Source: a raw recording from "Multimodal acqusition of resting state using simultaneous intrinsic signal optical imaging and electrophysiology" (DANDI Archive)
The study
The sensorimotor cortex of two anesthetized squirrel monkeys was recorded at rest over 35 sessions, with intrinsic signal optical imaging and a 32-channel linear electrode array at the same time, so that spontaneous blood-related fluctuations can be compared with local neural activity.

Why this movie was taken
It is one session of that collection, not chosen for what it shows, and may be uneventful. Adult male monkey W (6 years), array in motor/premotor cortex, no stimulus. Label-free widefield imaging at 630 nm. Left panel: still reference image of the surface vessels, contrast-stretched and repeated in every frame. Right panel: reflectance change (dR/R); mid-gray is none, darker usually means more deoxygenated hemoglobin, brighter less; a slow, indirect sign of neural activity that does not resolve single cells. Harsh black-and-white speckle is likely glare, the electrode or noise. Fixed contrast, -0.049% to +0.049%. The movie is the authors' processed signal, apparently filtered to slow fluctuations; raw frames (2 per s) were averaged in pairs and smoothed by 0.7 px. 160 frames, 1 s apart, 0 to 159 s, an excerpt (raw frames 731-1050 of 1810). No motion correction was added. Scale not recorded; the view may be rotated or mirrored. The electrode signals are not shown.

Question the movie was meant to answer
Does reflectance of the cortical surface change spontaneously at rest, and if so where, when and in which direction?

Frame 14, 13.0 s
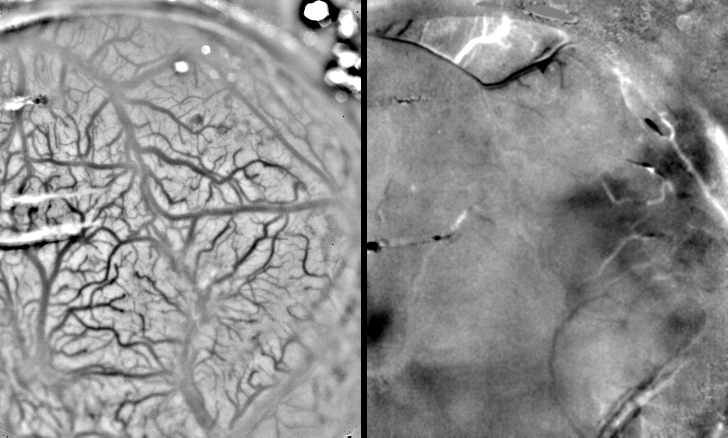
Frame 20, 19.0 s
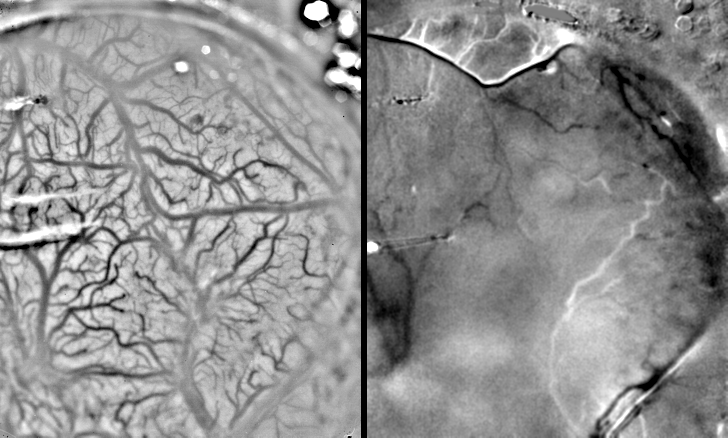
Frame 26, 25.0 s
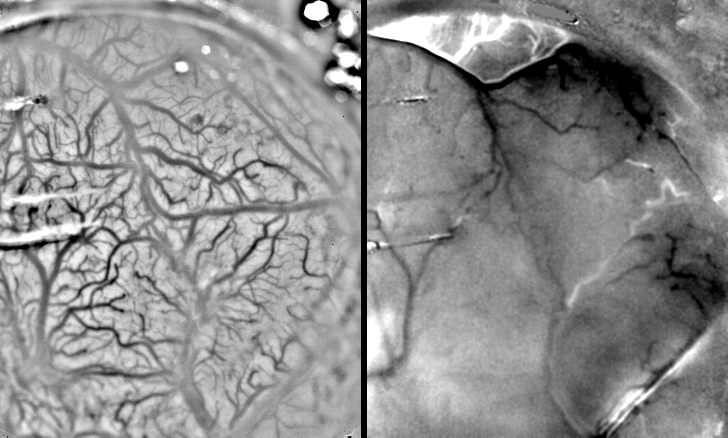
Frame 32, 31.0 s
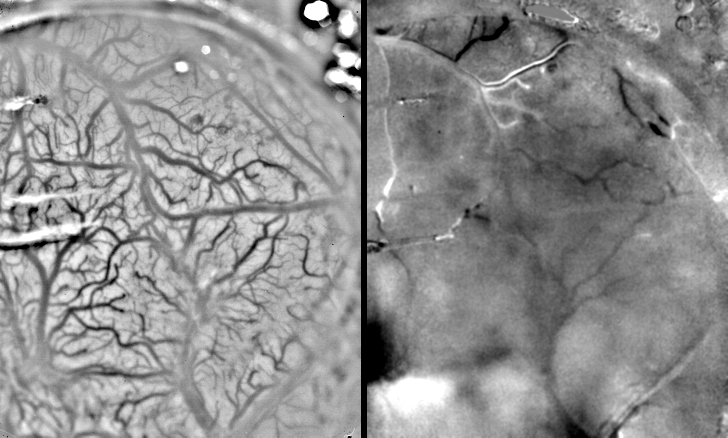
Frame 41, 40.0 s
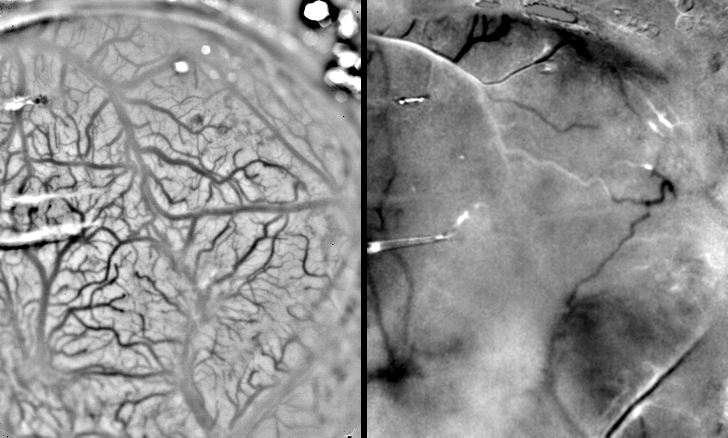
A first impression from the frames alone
Bright and dark lanes run side by side in the upper trunk and match the tributaries entering on each side. Seen: at about 13-16, 77-78, 98, 118-120 and 154-156 s the trunk carries parallel bright and dark lanes. The inner vein's signal continues up the trunk on the upper-end side of its junction, while the branch at the bend supplies a different lane. Knowledge: venous streams of different oxygenation can stay unmixed in laminar flow. Inference: the lanes would give flow direction and vein identity without a tracer. Paired edges also resemble sideways movement or a diameter change, so this is not settled.

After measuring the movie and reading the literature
Side-by-side stripes in a vein; two feeders matched
A large vein on one resting monkey's brain carries parallel bright and dark stripes, and two of the five side veins tested seem to feed a stripe that begins where they join, as if their blood stays in its own lane.

Veins on the cortical surface collect blood from patches of tissue whose blood supply drifts independently at rest. If flow is smooth, blood from two feeders need not mix at once, so a trunk could carry stripes that each copy a feeder. The first reader saw such stripes and asked whether they were movement artefacts.

What speaks against the full claim comes first. A stripe that begins at its feeder's junction was found for 2 of 5 tributaries in this movie, one of them only by partial correlation; three others showed no significant start. The matching did not repeat cleanly in any of the 4 other movies examined. Delays along the stripes did not show transit, and for the inner vein ran the opposite way. The lowest stripe already follows a lower-bank vein before that vein joins, so it partly reflects shared territory or tissue.

The stripes themselves are clear. Opposite-sign lanes lie inside the trunk in 79 of 160 frames after the upper-bank tributary joins. The upper-edge lane follows that tributary on one side of its entry (r=0.74) and opposes it on the other (-0.61); 0 of 5,000 surrogates reached this jump, and both halves show it. The inner vein's signal, after removing nearby tissue signals, persists up the trunk (0.92, 0.83, 0.54, 0.64) but is lost down it (0.46, 0.10, -0.40). The bend branch and inner vein occupy overlapping lanes only 2-3 pixels apart, so that separation is weak.

Movement is an unlikely cause. Shifts measured elsewhere predict 2-4% of the observed amplitude, and a nearby, sharper vessel shows a doublet 13 times smaller and unrelated. Stripes in two trunk segments do correlate (about 0.7), as vertical movement would give, but movement cannot switch sign at a tributary. Raw frames were unavailable. Averaging and time filtering cannot make feeder-specific lanes; an undocumented spatial filter could add halos and was not excluded.

Seen: lanes, and two feeder matches. Untested: flow direction, laminar streaming as the mechanism, and oxygenation versus blood volume, for which one wavelength is not enough.

Striped large veins appear by eye in all 5 other movies, in both monkeys. The record does not mention them, and no source paper was found. The nearest paper opened shows parallel streams in a microchannel (PMC5517621); retinal dye angiography is a closer precedent, from memory. What remains new is seeing this without dye in resting cortical imaging: a new case of a known kind, with the tributary reading resting on one movie.

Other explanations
1. Image movement: about 0.05. Shifts from mid-cortex, electrode and bone explain about 0% of the trunk pattern, predicted size 2-4% of observed. A sharper, roughly horizontal vessel (gradient about 3 times larger) has doublet SD 0.0030% against 0.0396% in the trunk, r=-0.05. Against my reading: A and B doublets correlate at 0.70-0.72, and the trunk's own vertical-shift estimate correlates at -0.82 with its doublet, as vertical movement would; that estimate is made from the lanes themselves. Shift fits had low R2 everywhere and no synthetic shift was injected. Movement cannot make a switch at T1's entry.
2. Vein diameter change: about 0.02. Would give matching edges.
3. Local tissue signal beside or through the vein: about 0.08. Likely explains much of the lowest lane; not the T1 switch or D1 partial pattern.
4. Overlapping separate vessels: about 0.02. One continuous dark band in the reference; depth not resolved.
5. Processing: about 0.03. Pair averaging, 0.7 px smoothing and a time filter act alike on neighbouring pixels and cannot create feeder-specific lanes. A global subtraction could flip signs, and an undocumented spatial high-pass could add opposite-sign halos beside strong vessels; neither was tested. The excerpt (320 of 1,810 raw frames) cannot create lanes but may over- or under-state how common they are. Clipping blunts peaks.

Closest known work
Nearest opened: PMC5517621 (matching passages only): two joining liquids form stable parallel streams in a microchannel. Same physics; differs in being artificial, without blood or cortex. What is left as new is only the setting: resting, label-free 630 nm fluctuations showing such lanes in a cortical vein.
PMC5041163 (matching passages): 630 nm intrinsic imaging in squirrel monkey somatosensory cortex; matched passages use vessels for alignment, no lanes.
PMC12320002 (matching passages): large-vein contributions to resting fMRI, citing Turner 2002 on downstream dilution in draining veins; no matched passage on unmixed lanes.
PMC7873496 (word search only): retinal oximetry review; no match for laminar, stream or mixing.
From memory, not tested: the laminar venous phase of retinal angiography, and streaming in the portal vein and basilar artery, are probably the closest biological precedents.

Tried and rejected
- Rigid shift as the main cause: rejected, with the caveats under rivals.
- Raw D1 correlation as proof of direction: rejected; partial correlation was needed.
- L1 as source of the lowest lane just past the bend: rejected; that point lies before L1's entry. My earlier statement that the lane order included L1 as an entering vein was wrong.
- Lag as a flow measure: did not support transit.
- Three further tributaries as replicates: not significant.
- Other movies: in rec_16217867 the lower tributary's lane (up to 0.56) lies on both sides of its entry; its inner vein gives weak, mixed values. In rec_16217863 values were mostly under 0.3 downstream. In rec_16217870 r=0.70 near the entry falls to about 0.2 downstream. CS 852 and the main movie's lower-right vein were judged from maps only, since output was cut; some paths left the frame.
- First profile run failed and another printout was truncated; rerun.

